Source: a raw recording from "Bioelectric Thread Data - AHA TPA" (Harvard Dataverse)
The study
The authors make fibrin threads seeded with human iPSC-derived cardiomyocytes (WTC-GCaMP6f line) and 5% cardiac fibroblasts, meant to carry excitation between pieces of heart tissue. Threads made under different conditions are optically mapped.

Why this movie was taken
It is one of repeated trials on a single thread, unpaced or paced at 0.5-2 Hz, so trials are not independent. Culture was RPMI/B27 (inferred from file names). Four panels show one field. Top: voltage-dye camera (di-4-ANEPPS), raw at left, -dF/F (0-2%) at right; motion and vibration dominate it, so it is not a reliable voltage readout. Bottom: GCaMP6f, raw at left, dF/F (0-15%) at right, bright = higher calcium. Channel identities are inferred. Stimuli from the trigger channel: 15 pulses, first at 0.30 s, then every 0.556 s (1.8 Hz); site logged as "top right". A stimulus does not imply a response. 409 frames of 20 ms (averaged from 1 ms frames), 0-8.18 s, the whole recording; 60 µm per pixel before 2x enlargement. Change is against a running baseline (2 s top, 4 s bottom), lightly smoothed, damped in dim areas. Motion is uncorrected; use of a contraction blocker is not recorded.

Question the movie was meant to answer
Does calcium in the thread change during pacing, where, and with what timing relative to the stimuli?

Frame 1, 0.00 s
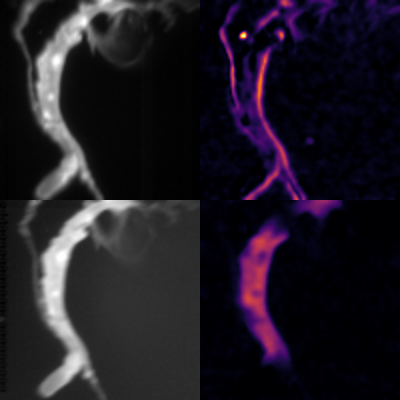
The thread is a fibrin scaffold populated by human iPSC-derived cardiomyocytes carrying GCaMP6f, with a few cardiac fibroblasts, and is meant to conduct excitation like a strip of heart muscle. In cardiomyocytes generally, an action potential opens L-type calcium channels, the entering calcium triggers release from the sarcoplasmic reticulum, myofilaments shorten, and SERCA and Na/Ca exchange then clear the calcium. Gap junctions pass the depolarization to neighbouring cells. Pacing at 1.8 Hz asks whether this thread's cells follow each pulse within 0.556 s, and where.

Cytosolic calcium is already above its running baseline along most of the thick curved segment, 0.30 s before the first recorded pulse. The cells are therefore in some phase of a transient that began before filming, either spontaneous or, if pacing was already running, probably driven by an earlier unrecorded pulse. One frame cannot show whether calcium is rising or falling. A second elevated patch lies at the upper edge, separated from the segment by a quiet stretch. The blunt lower branch and thin side strands show little change despite visible raw fluorescence, so they either have not been activated yet or hold few active myocytes. The edge-hugging voltage-dye signal suggests displacement, possibly contraction, rather than membrane potential.

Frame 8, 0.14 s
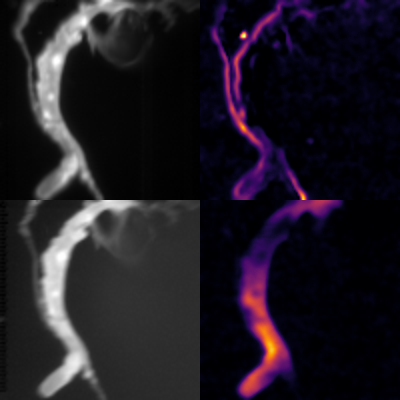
A calcium transient is passing down the thread: cells in the upper thick segment are recovering while those further down are still rising. Calcium falls first at the segment's upper end, peaks near the fork, and appears in the blunt lower branch only after 0.04 s, filling it by 0.14 s, so the branch does hold active myocytes. The order fits excitation passing between myocytes through gap junctions, with SERCA and Na/Ca exchange probably clearing calcium behind it, though regional differences in calcium kinetics could contribute.

The upper patch stays elevated, and a weaker rise extends from it into the formerly quiet arch. That may be separate or late activation, or partly motion. All this precedes the first recorded pulse, so this beat cannot be assigned to that pulse.

In the voltage-dye channel, the signal switches from the thread's inner to its outer margin, indicating sideways displacement, probably contraction-related, rather than voltage.

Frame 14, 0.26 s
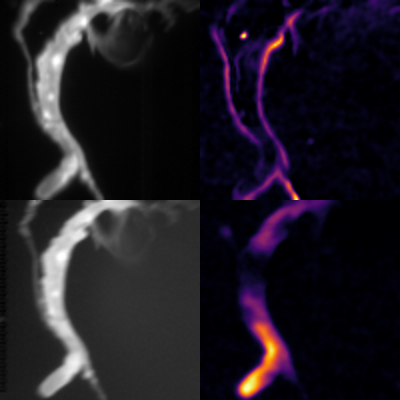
Two calcium transients now occupy the thread at once: the earlier one is ending in the lower branch while a second is moving down the upper arch. The middle of the thick segment returns close to its running baseline, probably as SERCA and Na/Ca exchange clear calcium, while the fork stays high and the branch keeps rising, strongest at its blunt tip. That completes the top-to-bottom order.

Behind a quiet gap, calcium rises progressively from the upper arch to the shoulder of the thick segment as the upper-edge patch fades. This supports separate activation over simple late recovery. The front covers about 2 mm in 0.12 s, a rough 2 cm/s if the field is 12 mm across as logged, or half that if 60 µm applies to the unenlarged pixel; either would suggest weak coupling or excitability. It still precedes the first recorded pulse, so it may be spontaneous or a delayed response to unrecorded pacing.

The thread's inner margin reappears in the voltage-dye channel from the arch downward, indicating renewed displacement, which may contribute to the arch signal.

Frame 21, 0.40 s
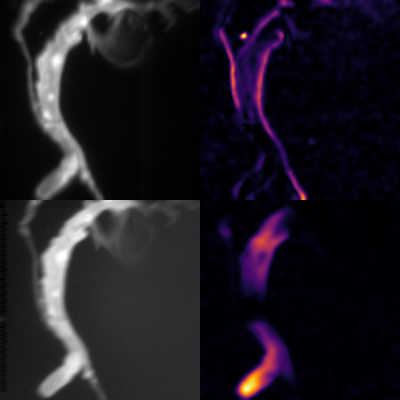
The second calcium transient keeps moving down the thread as the first finishes draining from below, so a trough of recovered cells travels between them. The rise spreads from the shoulder through much of the thick segment, about 3 mm in 0.14 s. This again gives roughly 2 cm/s and strengthens the case for slow cell-to-cell conduction. Calcium falls at the upper edge behind it, while cells at the shoulder are still rising, though to a lower level than the first beat reached at the fork.

The fork recovers next and the blunt tip last, having only begun to dim, as expected if SERCA and Na/Ca exchange clear calcium in the order cells were activated.

The first recorded pulse falls at 0.30 s, with no new calcium rise at the upper edge by 0.40 s. The advancing wave predates it. Cells there may still be refractory, the stimulus may not have captured, or the response may be delayed.

Displacement now appears along both sides of the thick segment, so motion may colour the shoulder's inner margin, but the rise spans the segment's width.

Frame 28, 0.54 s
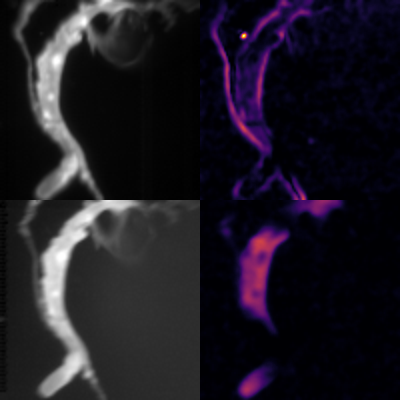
A third calcium rise starts at the upper edge while the second transient is still moving down the thread. The new rise is faint at 0.42 s, about 0.12 s after the first recorded pulse, then strengthens and spreads. It lies toward the logged stimulus site, so this favours a delayed response over failed capture. Slow conduction from outside the field could explain the lag, but one pulse cannot exclude coincidence or motion, since the edge there also shifts.

Cells in the arch have largely recovered, while calcium evens out along the thick segment. The second front advances about 2.5 mm in 0.14 s, still near 2 cm/s, into the taper above the fork. Calcium has returned to baseline at the fork and is falling fast in the blunt branch, last at its tip, probably through SERCA and Na/Ca exchange.

Two weakly changing spots match bright points in raw fluorescence, probably clumps or debris whose steady signal dilutes dF/F.

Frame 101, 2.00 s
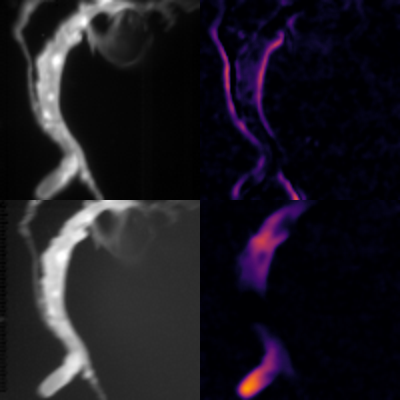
Every pulse now raises calcium at the thread's upper end, but one of these waves dies in the arch, so all cells from the shoulder down miss that beat. The transient that answered the 0.30 s pulse stops where the arch joins the wider shoulder at about 0.75 s and fades there by about 1.0 s. The thick segment then has no new rise until about 1.3 s. Because cells upstream responded and cells downstream did not, this is local conduction block rather than failed capture, and calcium-release alternans alone would not stop a wave at one place. The wave ahead had activated the lower arch only about 0.48 s earlier, less than the 0.556 s pacing interval, so cells at the junction were probably still refractory. A narrow arch driving a wider segment may add load, as thin-to-thick transitions favour functional block in heart muscle [PMC5874259].

The next wave, from the 0.856 s pulse, meets rested cells, reaches the fork near 1.60 s and the tip by 1.72 s, and crosses from edge to tip in about 0.67 s. Calcium had fallen well below its earlier between-beat level during the pause, so this beat makes a larger swing to a similar peak; recovery of membrane channels and refilled stores could both help.

Calcium at the upper edge rises again between 1.52 and 1.60 s, 0.11-0.19 s after the pulse at 1.411 s. This matches the earlier 0.12 s lag and favours delayed capture. The two transients before the first recorded pulse may therefore reflect unrecorded pacing.

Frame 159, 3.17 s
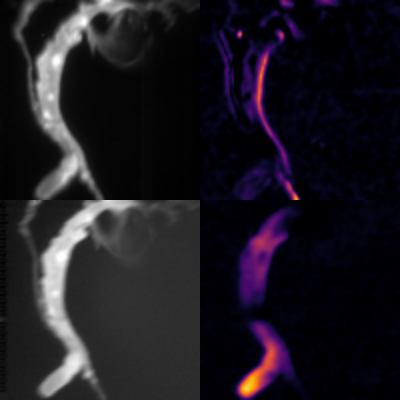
The lower branch now follows consecutive beats, so the earlier dropped beat was not part of a steady 2:1 pattern. Its calcium is high at 2.63 s, falls to baseline except at the tip by 2.83 s, then rises again behind a front that reaches the fork around 2.89 s and fills the branch by 3.11 s. The upper edge also responds again, 0.11-0.17 s after the 2.522 s pulse, further supporting delayed capture. The wave now filling the branch was already in the thick segment at 2.63 s, so it probably stems from the pulse before that.

At matching pacing phases, 2.00 and 3.11 s, calcium in the upper thread is nearly identical, but the taper and fork recover later the second time. They probably activated roughly 0.1 s later. Cells there may be incompletely recovered from inactivation, slowing conduction after the faster beat that followed the skip. This hints at Wenckebach-like lengthening before a drop, but slower calcium clearance could contribute, and these few beats cannot establish a cycle.

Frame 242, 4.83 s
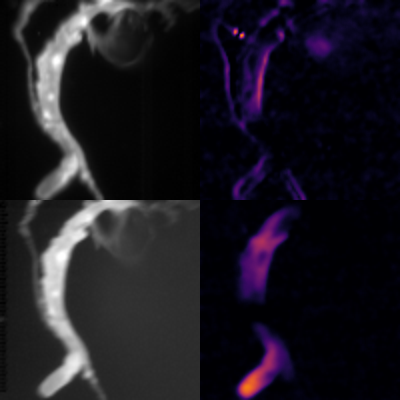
The thread has settled into a reproducible state in which its upper end and its lower branch answer every beat. Calcium at 4.29 and 4.83 s, one pacing interval apart, is nearly identical from arch to tip. Waves crossed from edge to tip in about 0.79 s and then 0.85 s on the first beats after the faster post-pause one, and now hold at 0.84-0.85 s with no further drop. Conduction therefore lengthened as suspected, but it levelled off instead of progressing to another block, as expected if recovery of excitability and the pacing interval have come into balance.

The upper edge rises again 0.10-0.16 s after the 4.189 s pulse, further supporting delayed capture. The preceding wave reaches the fork by about 4.57 s and the tip by 4.69 s. If it came from the 3.633 s pulse, the tip responds roughly 1 s late, so slow propagation (about 1-2 cm/s) keeps two waves in the thread.

Compared with 3.17 s at a similar phase, the tip is less elevated although its cells activate at nearly the same phase. The raw GCaMP signal at the tip peaks only slightly lower but falls less far between beats, so the smaller swing probably reflects calcium that is less completely cleared, more than a smaller peak.

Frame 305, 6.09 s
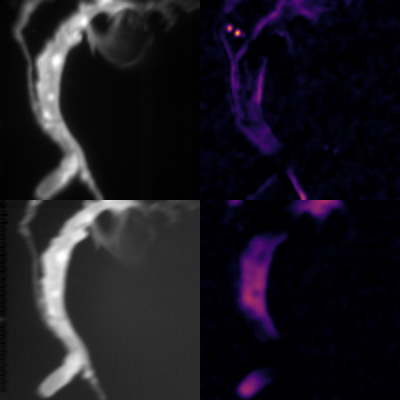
The thread keeps conducting in the reproducible pattern seen at 4.83 s, carrying parts of three calcium transients at once. Calcium at 5.95 s closely matches 4.83 s, two pacing intervals earlier, and the current state nearly repeats 5.55 s. Every wave entering the arch in this interval reaches the lower thread.

The upper edge rises again 0.1-0.17 s after the 5.856 s pulse, keeping delayed capture the best reading. The wave ahead leaves the arch at 5.69 s and is now entering the taper, about 6 mm in 0.40 s on a 12 mm field, so conduction is near 1.5 cm/s. Other engineered tissue of human iPSC-cardiomyocytes with 5% cardiac fibroblasts conducted at about 6 cm/s in an example map [PMC7381987], so this thread is slow, probably through weak coupling or low excitability. If all beats captured, the edge, thick segment and fading tip carry responses to the 5.856, 5.300 and 4.744 s pulses.

The cells between these waves are only partly recovered. The running baseline makes them look quiet, but raw GCaMP fluorescence at the fork and tip bottoms out about 10% above the level reached during the earlier missed beat, so SERCA and Na/Ca exchange probably clear only about half of the elevation before the next beat. Slow release of calcium from the indicator could contribute.

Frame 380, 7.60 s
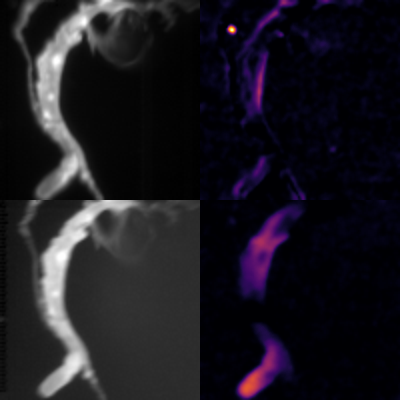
The thread is still conducting at a steady 1:1, its calcium pattern essentially unchanged since 6.09 s. Two pacing intervals later, at 7.20 s, the same edge, thick segment and fading tip are elevated, and the current state nearly repeats 7.06 s. No beat is skipped in this interval.

Cells at the upper edge respond 0.10-0.16 s after the 6.967 s pulse. Their wave crosses the arch and is now in the thick segment, while the preceding one, probably from the 6.411 s pulse, fills the tip by 7.46 s, about 1 s late. Conduction stays near 1.6 cm/s. The edge has not yet answered the 7.522 s pulse, as its usual lag predicts.

The states at 0.00 and 0.26 s fit these same pacing phases, which favours unrecorded earlier pacing, with a pulse near -0.81 s probably driving the first wave and one near -0.26 s the upper-edge patch.

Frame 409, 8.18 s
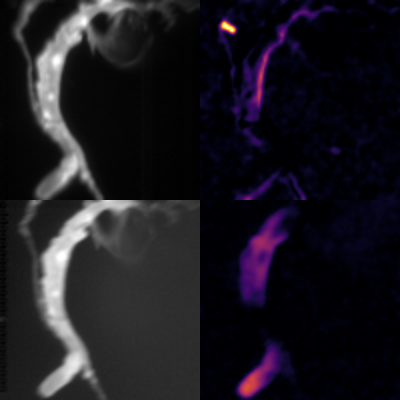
The thread completes another cycle of 1:1 conduction, and 8.18 s nearly repeats 7.60 s, about one pacing interval earlier. The upper edge answers the 7.522 s pulse by 7.70 s, and that transient then crosses the arch into the thick segment. The wave ahead, probably from the 6.967 s pulse, passes the taper and fork and reaches the blunt tip about 1.0 s after that pulse, filling the branch by 8.08 s, while the fork recovers first and the tip still holds calcium. The front covers about 3.6 mm in 0.20 s, still near 2 cm/s in this lower stretch.

Recording ends 0.10 s after the last pulse (8.078 s), so the missing edge response does not show failed capture.

Overall, calcium transients travel from edge to tip, spanning the thread's width. The only dropped beat was the one that failed where the arch joins the shoulder, which silenced everything downstream rather than the branch alone. The stable lag strongly favours pacing-driven conduction, slow probably through weak coupling or low excitability. The thin side strands show no clear transient.

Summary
The thread's iPSC-derived cardiomyocytes carry calcium transients from the upper edge to the blunt lower branch at about 1.6 cm/s once steady, if the field is 12 mm across as logged (half that if 60 µm applies to the unenlarged pixel). Successive waves coexist, separated by only partly recovered cells. This fits excitation passing through gap junctions, with L-type entry and sarcoplasmic reticulum release raising calcium and SERCA and Na/Ca exchange probably clearing it; the movie does not test these molecules.

Two transients were already under way before the first recorded pulse. The upper edge answered that pulse (0.30 s) at about 0.42 s, but its wave stopped at about 0.75 s where the arch joins the wider shoulder, so every cell below missed one beat. The next wave crossed from edge to tip fastest, in about 0.67 s; later ones took 0.79 and then 0.85 s, and every beat was conducted to the end. The voltage-dye channel mainly reports displacement, much of it in step with the beats.

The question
Yes, calcium changes throughout the arch, thick segment, fork and branch during pacing. The upper edge rises about 0.10-0.19 s after each pulse, the upper taper about 0.75 s after once steady, and the tip about 1.0 s after. Twelve of the thirteen pulses with time to reach the taper have a matching transient; the 0.30 s pulse does not. Side strands show no clear transient.

The answer is clear for location and order, and strong but not complete for cause. The stable lag favours capture. In two unpaced recordings from the same day, a similar-looking thread fired only once in 8 s each, starting within the thick segment and spreading both ways, unlike these edge-to-tip waves. Earlier unrecorded pacing therefore explains the first two waves better than spontaneous activity.

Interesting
1. Conduction failed at one place, the arch-shoulder junction. The wave ahead had passed the lower arch only about 0.48 s before the blocked one, and transit lengthened over the beats after the pause, which fits a Wenckebach-like episode with slow recovery of excitability; a narrow-to-wide step may add load. Two other 1.8 Hz trials of this thread first followed alternate pulses, then, soon after changing to 1:1, lost one wave at the same junction; at 1.2 Hz none was lost. Confidence is high for the site, moderate for the mechanism. Step the pacing rate with contraction blocked, then stain the junction for connexin 43.

2. Calcium does not clear fully between beats. From the pause to 3.3 s, the raw fork signal's floor rises by about 13% while its peaks fall only about 1%, so the shrinking dF/F is mostly a rising floor rather than bleaching or smaller peaks. Slow SERCA uptake at this rate could explain it; indicator kinetics could contribute. Confidence is moderate. Use a fast ratiometric dye at several rates, with and without SERCA block.

3. The blunt tip often has the largest dF/F, also at 1.2 Hz and in spontaneous beats, so a lasting local property is likely. A sealed end with no downstream cells to charge, high cell density or low resting fluorescence could explain it. Confidence is low to moderate. Pace from the tip, use ratiometric calcium imaging, and stain for cardiomyocytes.

